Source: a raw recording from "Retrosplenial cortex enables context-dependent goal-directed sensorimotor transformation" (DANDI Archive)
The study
Thirsty head-fixed mice can earn water by licking within 1 s of a brief single-whisker deflection, but only during one of two background noises, which alternate every 20 trials; licking after a tone is always rewarded. The authors ask how context changes cortical activity from sensation to movement.

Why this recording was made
It is one of many task sessions, not chosen for what it shows. Awake mouse PB188 (line inferred), left dorsal cortex through the skull, widefield jRGECO1a: brighter means more population calcium, but blood volume also alters brightness. Single cells are not resolved. One dF/F panel, black -3.1% to white +10.2%, relative to each pixel's 25th percentile; no haemodynamic, motion or bleaching correction added. Anterior right, lateral up, midline at bottom; top right corner is outside the brain and can flicker. Approximate positions (x, y %): whisker S1 (36,42), whisker S2 (34,26), tongue/jaw M1 (74,52), whisker M1/M2 (70,81), retrosplenial (43,90). Each of 200 frames averages 15 raw frames (0.15 s); 0-29.85 s; pixels 27.8 µm. Brown noise (whisker not rewarded): whisker deflection 2.9 s; no-stimulus trials 12.7 and 23.9 s; no lick response in any. Other movements are not listed.
Question for the movie: does cortical brightness change around these trials or between them, and if so where and when?

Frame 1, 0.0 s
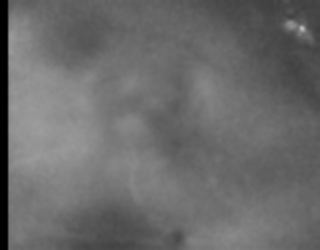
The dorsal cortex of an awake, thirsty mouse is already active before any stimulus, and unevenly so. Most areas sit slightly above their own low baseline. jRGECO1a signal is highest in posterior cortex behind whisker S1, probably visual areas, and moderate in and medial to whisker S1. It is lowest in retrosplenial cortex near the midline and in a posterolateral patch. Neither tongue/jaw M1 nor whisker M1/M2 stands out as a focus. This is probably spontaneous, state-dependent activity, but one frame cannot separate it from a slow blood-volume difference.

jRGECO1a fluoresces more when calcium enters firing neurons, so each pixel pools many cell bodies, dendrites and axons. In other work, a whisker deflection travels through brainstem and thalamus to contralateral S1 and S2 within tens of milliseconds, then reaches whisker motor cortex. If the animal decides to lick, tongue/jaw motor cortex joins in. Whisking and posture changes can also drive broad activity without any stimulus.

Here brown noise signals that whisker deflection earns nothing. The deflection at 2.9 s therefore tests whether the sensory response survives when no lick follows, and the two no-stimulus trials show what the cortex does unprompted. At 0.15 s per frame, the order of areas within a fast response will be blurred.

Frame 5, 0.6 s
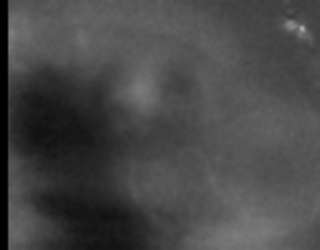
The posterior cortex drops out of its active state within about half a second, with no stimulus delivered. Posterior retrosplenial cortex dims first, at 0.2 s, partly recovers, then falls again by 0.6 s. The areas behind whisker S1, probably visual, fall mostly after 0.2 s, from the most active region to below their own low baseline. The fall is graded: whisker S1 and limb cortex lose roughly 2.5 points of dF/F against 6.5 in visual cortex, face S1 about 2, and frontal motor areas only about 1. The small posterolateral patch that was low at the start instead rises a little.

A compact focus just anterolateral to the marked whisker S1 site holds its signal as its surroundings quiet, so somatosensory neurons there are probably still firing, perhaps from a small whisker movement.

The posterior fall probably reflects reduced firing while indicator calcium clears, as in spontaneous fluctuations of quiet wakefulness. Its speed and patchiness argue against blood volume as the sole cause, but do not exclude a contribution. Such large spontaneous swings set a demanding background for judging the 2.9 s response.

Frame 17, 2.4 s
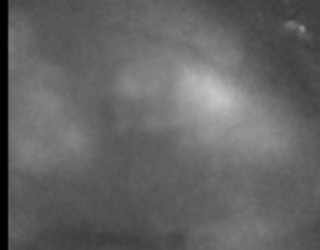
Orofacial sensorimotor cortex switches on about 0.8 s before the whisker stimulus, so this activation is not a sensory response to it. Tongue/jaw S1 first dips, to about 1% below its low baseline at 1.4 s. Between 1.8 and 2.1 s a strong jRGECO1a focus then appears there, anterior to whisker S1, and by 2.4 s its flank reaches tongue/jaw M1. The site between whisker S1 and S2, active at 0.6 s but faded by 1.2 s, also returns, to at least its earlier level. Whisker M1/M2 rises much less.

A spontaneous jaw, tongue or face movement, with its sensory feedback, would fit this pattern, but no movement record confirms it. The abrupt onset favours neuronal calcium over blood volume alone.

Posterior cortex follows its own course: retrosplenial cortex recovers by 0.9 s, weakens again around 1.1 s and settles near baseline, while probable visual areas are lowest at 1.2 s, then climb above baseline by 2.4 s. That late rise could reflect arousal or rebound.

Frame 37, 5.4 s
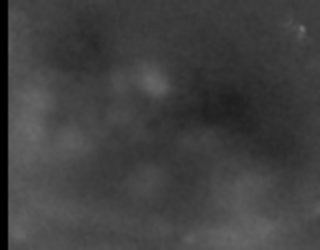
Whisker S1 shows a faint response just after the deflection, and much larger activity follows later. The orofacial activation ends first, so the stimulus meets a nearly uniform cortex close to its low baseline. At 3.0 s a compact jRGECO1a focus, about 1% above its prestimulus level, appears at whisker S1, with a weak arc toward S2. Place and timing fit the sensory volley, which in a similar task reaches S1 in about 30 ms and whisker motor cortex in about 50 ms (PMC7901152). One weak response cannot exclude a coincidence.

By 3.3 s activity peaks more broadly, in whisker and face S1, tongue/jaw M1 and probable visual cortex, then partly subsides at 3.5 s. Stronger foci form by 3.8 to 3.9 s, beside and anterior to whisker S1 and in face S1. That is late for the direct volley, so whisking or facial movement is more likely, perhaps triggered by the touch, perhaps spontaneous. A thin vessel outline also hints at blood or motion effects.

The patch anterior to whisker S1 weakens by 4.3 s, flares again at 4.5 s, then falls below baseline by 5.0 s, just after face S1 does; probable visual cortex stays active. By 5.4 s a small somatosensory focus has returned, but orofacial cortex is suppressed. Withdrawn drive or inhibition probably contributes.

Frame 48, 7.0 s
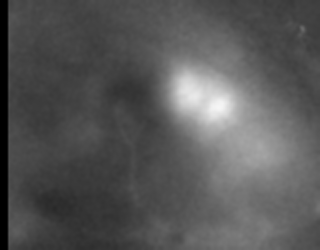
Face and anterior somatosensory cortex swings from suppression through a series of bursts that ends in a strong orofacial one, with no listed stimulus. Orofacial cortex reaches its deepest low at 5.6 to 5.7 s. At 5.9 s the patch between whisker S1 and face S1 then flares to about 6.5% for a single 0.15 s frame and is gone by 6.0 s. A weaker burst near tongue/jaw S1 follows at 6.2 s, while whisker M1/M2 and medial frontal cortex begin a slower rise.

From 6.5 s activity advances through the face map: jRGECO1a peaks just anterolateral to whisker S1 while tongue/jaw S1 is still low, lies farther forward by 6.6 s, and by 7.0 s forms two adjoining peaks in probable face and mouth S1, up to about 9%, with weaker activity across tongue/jaw M1.

Spontaneous whisking followed by jaw or tongue movement, with sensory feedback driving S1, would fit, but movement is unrecorded. Single-frame bursts favour neuronal calcium. Cortex near whisker S1 and posteromedial cortex dim as the face area peaks, so this is not global brightening. A vessel outline visible from 6.3 s suggests movement or blood changes also contribute.

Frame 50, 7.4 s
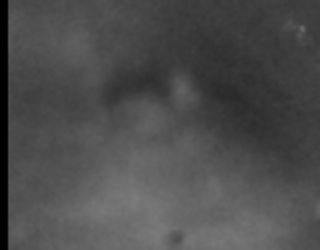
The orofacial burst ends almost as fast as it began, and activity moves medially. Probable face and mouth S1 loses most of its jRGECO1a signal by 7.2 s, and by 7.4 s a band through tongue/jaw M1 is slightly below baseline. Only a weak remnant of the more posterior face focus survives. Firing must have dropped abruptly. The fall is fast for indicator clearance alone, so motion or blood absorption may add to it. As after the 3.9 s burst, the dip is consistent with withdrawn drive or local inhibition.

Medial and posteromedial cortex, including retrosplenial areas that were still low at 7.2 s, then rises above baseline by 7.4 s, along with cortex just medial to whisker S1. Whisker M1/M2 stays moderately active. This could reflect a posture or limb movement, or an arousal-linked shift, but no movement is recorded. A strip between whisker S1 and S2 stays low throughout, so the rise is not global. No listed stimulus accompanies this switch.

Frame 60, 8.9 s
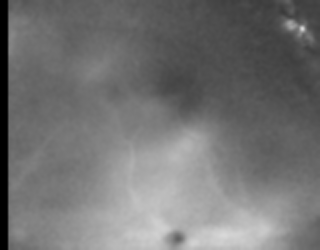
Limb and midline cortex switch on abruptly at the end of this interval, with no listed stimulus. The medial rise seen at 7.4 s proves brief: by 7.7 s cortex medial to whisker S1 has dimmed and a posteromedial strip, including retrosplenial cortex, is low. At 7.8 s a compact jRGECO1a burst appears just anterior to the whisker S1 and S2 sites, with a weak band reaching toward motor cortex. It is gone one frame later, and only a weaker focus returns by 8.6 s.

Retrosplenial cortex recovers by 8.1 s, then medial cortex jumps between 8.7 and 8.9 s. Activity now fills probable limb S1/M1, at about 6% in both forelimb and hindlimb areas, and is at least as strong along the midline through retrosplenial cortex and in medial frontal areas beside whisker M1/M2. The earlier face-area focus falls low, so the rise is not uniform.

A limb or posture movement with sensory feedback would fit. Sharper vessel outlines and sudden flicker outside the brain suggest actual motion. The midline part is the least certain, because calcium-insensitive tdTomato also brightens in midline and frontal regions during such tasks (PMC8285666).

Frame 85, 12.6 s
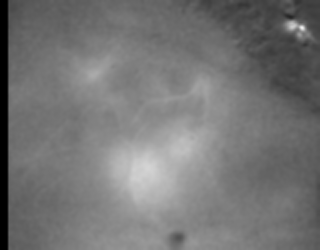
Limb sensorimotor cortex stays engaged for nearly 4 s in repeated bursts, all before the no-stimulus trial at 12.7 s. Forelimb cortex surges first, to about 10% at 9.0 s, and brightens again at 9.8 s in a broader burst that also includes face S1, tongue/jaw M1 and anterolateral motor cortex. Midline and medial frontal activity wanes by 10.1 s but returns with later bursts. From 10.5 s the balance shifts to cortex medial to whisker S1, probably hindlimb or trunk, which strengthens by 10.8 s and exceeds the +10.2% display limit from 12.0 to 12.3 s. It has lost part of its signal by 12.6 s.

Repeated stepping, pushing or posture adjustment, with proprioceptive and tactile feedback, would fit. Flicker outside the brain lasts through the whole run, so real movement is likely. A smaller focus near whisker S2 is also active and could be limb S2 sharing this drive. Whisker S1 stays comparatively quiet, and posterior cortex brightens separately around 10.7 to 11.4 s.

The compact, rapidly changing focus favours neuronal calcium, although vessel outlines and changes at the brain edge suggest that motion adds to it.

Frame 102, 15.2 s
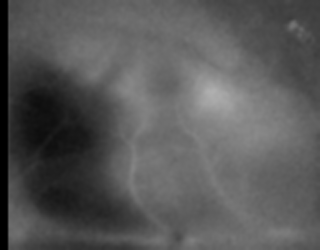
Limb cortex ends its long run of bursts, orofacial cortex takes over, and posterior cortex falls unusually low. The no-stimulus trial at 12.7 s lands inside this run: the limb focus starts rising again within about 0.2 s, passes the display limit at 12.9 s and is broadest at 13.2 to 13.4 s, covering forelimb and hindlimb areas. As nothing was delivered and limb bursts were already recurring, this is probably another spontaneous movement. The focus stays strong through 13.8 s, drops by 14.3 s, rebounds at 14.6 s and is gone by 15.2 s. The flicker outside the brain that began with it at 8.9 s fades at about the same time, which supports body movement. As limb activity disappears, jRGECO1a rises in probable mouth or face S1 beside tongue/jaw M1; the mouse makes no lick response, so a facial or jaw movement outside the response window is possible.

Posteromedial cortex dims first, at 14.7 s, though it flickers; by 15.2 s the low covers probable visual areas and much of retrosplenial cortex, as in the shallower fall at 0.6 s. Its speed and regional border suggest a coordinated drop in firing. Delayed vasodilation could deepen it, and one vessel turning from dark to bright indicates blood or motion effects.

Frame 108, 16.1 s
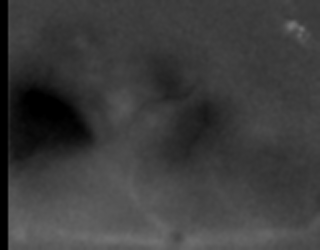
Somatomotor cortex quiets, while probable visual cortex falls far below its baseline and separates from its medial neighbours. At 15.2 s these areas looked like one low, but they now diverge: probable visual cortex drops below the -3.1% display limit by 15.8 s and its centre is still there at 16.1 s, although the area below the limit has shrunk. Retrosplenial and posteromedial cortex instead swing up and down from frame to frame, ending near or above baseline. Swings this fast are poorly explained by vasodilation. The distinct border favours coordinated loss of firing within visual areas, although the display limit exaggerates its sharpness. In other work, awake mouse visual and retrosplenial cortex show spontaneous bouts of 5-Hz oscillation lasting about half a second (PMC12894671). The medial swings could be related, but 0.15 s frames cannot resolve that rhythm, and the sustained visual low is a different pattern.

Mouth or face S1 stays active until 15.5 s, then fades and is gone by 16.1 s. From 15.9 s, probable forelimb cortex and a patch anterior to whisker S1 and S2 dip, probably from withdrawn movement drive, with blood absorption possibly adding. No listed stimulus accompanies this.

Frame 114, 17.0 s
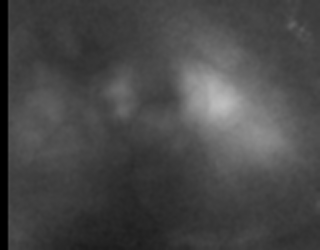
Orofacial cortex starts a new burst, and this time the motor side appears to lead. A weak jRGECO1a focus arises at 16.4 s just anterior to the tongue/jaw M1 site. Probable mouth or face S1 follows weakly at 16.6 s, then surges by 16.8 s and becomes the stronger peak at 17.0 s, with activity spanning tongue/jaw M1. A self-generated jaw or tongue movement followed by sensory feedback would fit, although movement is unrecorded and no stimulus is listed. A focus at and just lateral to whisker S1 also strengthens by 17.0 s, so whisking may accompany it.

The low in probable visual cortex spreads again at 16.2 s, then mostly lifts between 16.4 and 16.5 s and ends slightly above baseline. That abrupt return favours synchronous resumption of firing over vascular recovery alone. Tongue/jaw S1 and the adjoining edge of forelimb cortex are lowest at 16.2 s, so the burst begins in cortex that has just been suppressed. Medial and retrosplenial cortex dims by 17.0 s, so this is redistribution, not global arousal.

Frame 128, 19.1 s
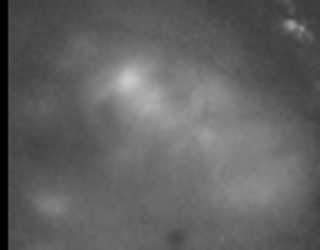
Orofacial cortex works in repeated bouts, then hands over to whisker-related cortex. Probable mouth or face S1 and tongue/jaw M1 lose most of their signal by 17.4 s, are strong at 17.7 and 18.0 s with a dip between, fall at 18.2 s, then stay high from 18.5 to 18.9 s, with jRGECO1a reaching about 9%. Repeated jaw, tongue or face movements with sensory feedback would fit.

The somatosensory patch just anterior to whisker S1 often alternates with them. It bursts alone at 17.6 s, reaching about 6%, one frame before the orofacial rise, is low at 18.0 s, and flares again at 18.2 s as orofacial cortex dips. The alternation is not strict: both are active at 18.5 to 18.6 s before the patch drops at 18.8 s. The patch may lead some bouts, so these renewals give no sign of the motor lead suggested at 16.4 s.

By 19.1 s orofacial cortex is fading and the strongest focus lies between whisker S1 and S2, while cortex around and anterior to whisker M1/M2 and a posteromedial patch also rise. Spontaneous whisking, perhaps with wider arousal, could explain this, as no stimulus is listed. Brightening outside the brain suggests motion may add to the broad rise, but hardly to the compact focus.

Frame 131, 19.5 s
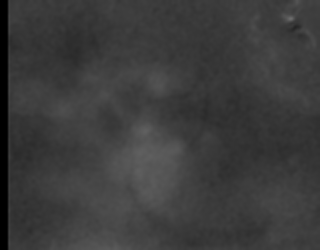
The broad, probably whisking-related activation shuts down within about 0.45 s, leaving most of dorsal cortex near its low baseline. The shutdown is staggered: by 19.2 s tongue/jaw M1 and the lateral frontal areas lose most of their jRGECO1a signal, while the focus between whisker S1 and S2 loses about half and fades by 19.4 s. Probable limb and trunk cortex medial to whisker S1 and posteromedial cortex near the retrosplenial site instead brighten briefly, then fade. By 19.5 s only a weak patch persists in probable limb cortex, while orofacial cortex sits slightly below baseline.

This lateral-to-medial handover resembles that at 7.4 s. A whisker or face movement ending in a small posture adjustment would fit, but a brief spread of arousal-related activity is equally possible. The regional order argues for falling neuronal drive. Still, so wide a drop probably includes some motion or blood-volume change, since brightness outside the brain also shifts. No stimulus is listed here.

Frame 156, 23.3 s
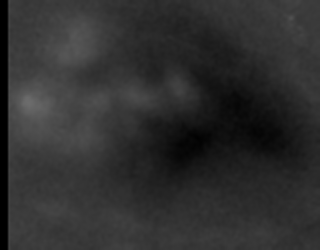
Somatosensory cortex just anterior to whisker S1 swings from a burst into deep suppression and back, with no listed stimulus. At 20.1 s jRGECO1a rises broadly, peaking in probable face S1 with a second focus near whisker S1. The face focus is gone by 20.4 s, and at 20.7 s probable limb cortex is low while the somatosensory patch is still active. That patch falls at 21.0 s and lies below the -3.1% display limit for most of the next second, deepest and widest at 21.5 s.

Coordinated silence, from withdrawn input or local inhibition, probably explains this. Light scatter and the display limit would make it look rounder and more uniform. Tongue/jaw M1 behaves differently: from 21.2 to 21.9 s it is low in every other frame and near baseline between. A rhythm near or above 3 Hz is likely, but 0.15 s frames cannot give its true rate, and blood volume cannot change so fast.

Orofacial cortex, including tongue/jaw M1, bursts at 22.1 s while a smaller low persists beside it. The silenced patch itself bursts at 22.5 s, only 0.45 s later, too quickly for vascular recovery alone, and activity passes to probable forelimb cortex by 22.7 s. After one more brief flicker of the patch at 23.1 s, forelimb and orofacial cortex are suppressed by 23.3 s, while posterior cortex stays modestly active.

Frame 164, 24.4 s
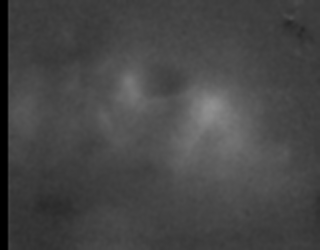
Face somatosensory cortex fires, falls silent and restarts around the no-stimulus trial at 23.9 s, so this rise needs no whisker deflection. The suppression seen at 23.3 s is interrupted at 23.4 s by a moderate jRGECO1a burst in probable face S1, anterior to whisker S1. By 23.7 s that burst has gone and most of dorsal cortex is dim, with the deepest low just anterior to whisker S1.

A weak focus returns anterior to this low by 23.9 s, shifts slightly forward and medially at 24.0 s, then strengthens. By 24.3 s a second focus joins between whisker S1 and S2. At 24.4 s the face focus dominates, with activity reaching tongue/jaw M1 and probable forelimb cortex, while a gap between the foci and a posteromedial patch stay low.

Spontaneous whisking and facial movement would fit, with sensory feedback recruiting neighbouring maps. The vessel outline at 23.7 to 24.0 s suggests motion or blood volume contributes to the broad dip and recovery, but less plausibly to the compact foci.

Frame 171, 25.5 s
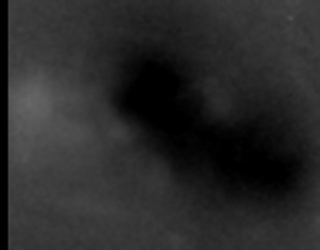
Somatosensory cortex fires through a shifting series of foci, then falls silent together with frontal orofacial cortex. Probable face S1 loses most of its 24.4 s burst by 24.6 s, resurges at 24.8 s, and by 24.9 s the strongest jRGECO1a focus lies just anterior to whisker S1 and S2. That is the gap that was low at 24.4 s, so it is responsive cortex rather than a fixed shadow. Successive whisker and face movements, with changing sensory feedback, would fit.

The burst is gone by 25.2 s. By 25.5 s a low beyond the -3.1% limit runs from the burst site through tongue/jaw M1 into frontal cortex, deepening mostly within one 0.15 s frame. Withdrawn drive could explain the somatosensory part, but the frontal low began at 24.6 s, before the peak, suggesting a separate inhibition or loss of input. So fast a drop is hard to attribute to blood volume alone, though it may add. A face S1 patch is partly spared and probable visual cortex stays active, so the silence is regional.

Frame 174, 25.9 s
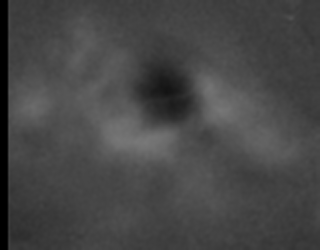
Face somatosensory and frontal orofacial cortex flip between silence and activity almost frame by frame. The low seen at 25.5 s has largely lifted by 25.6 s, when a small face S1 focus appears. The low returns at 25.8 s, again reaching past tongue/jaw M1. By 25.9 s the frontal part has reversed into a moderate band from face S1 through tongue/jaw M1, while a compact low persists anterior to whisker S1 and S2. A single post-burst silence cannot explain such reversals.

Rhythmic drive or inhibition at about 3 Hz or faster is possible, perhaps linked to facial movement, but 0.15 s frames would alias it and movement is unrecorded. Vasodilation is too slow for such reversals. A vessel line crossing the low suggests that motion or blood effects contribute.

Whisker S1 itself and a curved strip along the medial edge of the low, toward forelimb cortex, instead brighten at 25.8 s and stay active, so neighbouring body maps follow different time courses.

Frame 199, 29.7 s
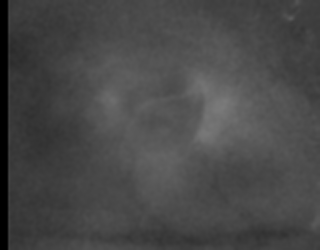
Orofacial, somatosensory and visual cortex each swing between activity and suppression on their own schedules, with no listed stimulus. The weak band of 25.9 s becomes strong in face S1, tongue/jaw M1 and frontal cortex by 26.1 to 26.3 s, dips, and bursts again at 26.6 s. The patch anterior to whisker S1 and S2, where the compact low had been, flickers on at 26.9 s, goes dim with most of dorsal cortex at 27.2 s, then peaks at 27.6 s with jRGECO1a near 6% and stays active to 27.9 s. Those neurons therefore often alternate with their neighbours.

Probable visual cortex is suppressed as the patch peaks, and at 28.1 s both it and posterior retrosplenial cortex fall below the display limit, the second such posterior silence after that at 15.8 s. Visual cortex is bright again at 28.5 s, just before orofacial cortex reaches its own deep low at 28.7 s. Face S1 restarts by 29.0 s. At 29.7 s activity is broader and weaker, with a small focus near whisker S1 and a patch in probable limb cortex.

Successive face and whisker movements could drive the somatomotor changes; the visual reversal probably reflects state. Sharp vessel outlines suggest motion or blood volume inflates the final broad rise.

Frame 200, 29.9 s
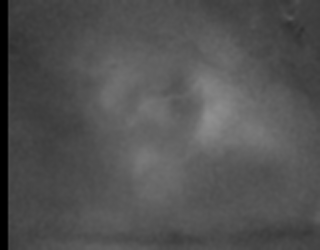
Most of dorsal cortex gains a little activity as the recording ends, with face and orofacial cortex still the strongest part. In this single 0.15 s step, jRGECO1a rises by roughly 0.5 to 0.9 points of dF/F almost everywhere, including whisker M1/M2, retrosplenial and visual cortex. The clearest peaks are in probable face S1, extending into tongue/jaw M1, in probable limb cortex, and just anterior to whisker S1. A gap between the face and whisker foci stays comparatively dim.

Spontaneous facial movement with sensory feedback would fit the orofacial part, and rising arousal, motion or blood volume could each add an even rise across areas. One frame cannot separate these or show whether a burst follows.

A limb burst exceeded the display limit during the 12.7 s no-stimulus trial, and other strong bursts fell between trials. Large activity therefore occurs without whisker deflection, both within and between trials, and one deflection cannot isolate a sensory effect.

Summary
Dorsal cortex contains body maps and visual and midline association areas, which share inputs but can change activity separately. jRGECO1a reports their pooled calcium, mixed here with blood-volume and motion effects.

The awake cortex never settled for long. Posterior activity fell by 0.6 s, and orofacial cortex was active at 2.4 s but quiet by the 2.9 s deflection. Whisker S1 then showed a faint focus at 3.0 s, activity spread by 3.3 s, and stronger somatosensory foci at 3.9 s gave way to suppression by 5.0 s. A patch anterior to whisker S1 burst at 5.9 s and face areas at 7.0 s, and activity had moved medially by 7.4 s. Probable limb cortex fired repeatedly from 8.9 to 14.7 s. Probable visual cortex then fell very low until about 16.5 s, while orofacial bouts ran from 16.8 to 18.9 s. From 20.1 s, face, whisker and limb regions alternated between activity and suppression, with a long silence anterior to whisker S1 from 21.2 to 22.1 s, ending in a modest broad rise at 29.9 s. Spontaneous movement, its sensory feedback and changing arousal probably drove much of this. Movement was not recorded, but flicker outside the brain accompanied the limb run.

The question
Yes: brightness changes both around and between trials. After the 2.9 s deflection, a compact focus about 1% above its prestimulus level appears at whisker S1 at 3.0 s. Its place and timing match the focus after deflections in other recordings of this task, and none appears there around the two no-stimulus trials, so a weak sensory response is likely, though similar local contrast arises spontaneously at 6.5 s. The broader rise at 3.3 s and the foci at 3.9 s could be later processing or movement. Around 12.7 s, probable limb cortex continues an earlier bout, beyond the display limit at 12.0 and again at 12.9 to 13.4 s. Around 23.9 s, face S1 dims and restarts, with clear foci at 24.4 s. Between trials, orofacial (7.0 s), limb (9.0 s) and visual (16.1 s) areas change strongly. One deflection, in one context, cannot test context effects.

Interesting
1. Probable visual cortex drops as a block (15.8 to 16.4 s; see 16.1 s), while retrosplenial cortex fluctuates separately; at 28.1 s both fall together. This could be area-wide silencing. Moderately confident it is regional, less that it is neuronal. Test with retinotopic mapping, haemodynamic correction and electrode recordings.

2. A patch anterior to whisker S1 and S2 is low between active foci at 24.4 s, peaks at 24.9 s, is low at 25.9 s and peaks again at 27.6 s, and tongue/jaw M1 flips every frame from 21.2 to 21.9 s while the patch stays silent. Neighbouring body maps may compete through inhibition, follow successive movements, or carry a rhythm too fast for these frames. Confident in the alternation, unsure of the cause. Test with face video, the unbinned raw frames and interneuron silencing.

3. Lateral activity gives way to medial activity at 7.4 s and around 19.2 s. Face movements may end in posture adjustments, or arousal may spread. Low confidence from two examples. Test across sessions with body video and pupil measurements, using calcium-insensitive fluorescence to control for motion and blood.

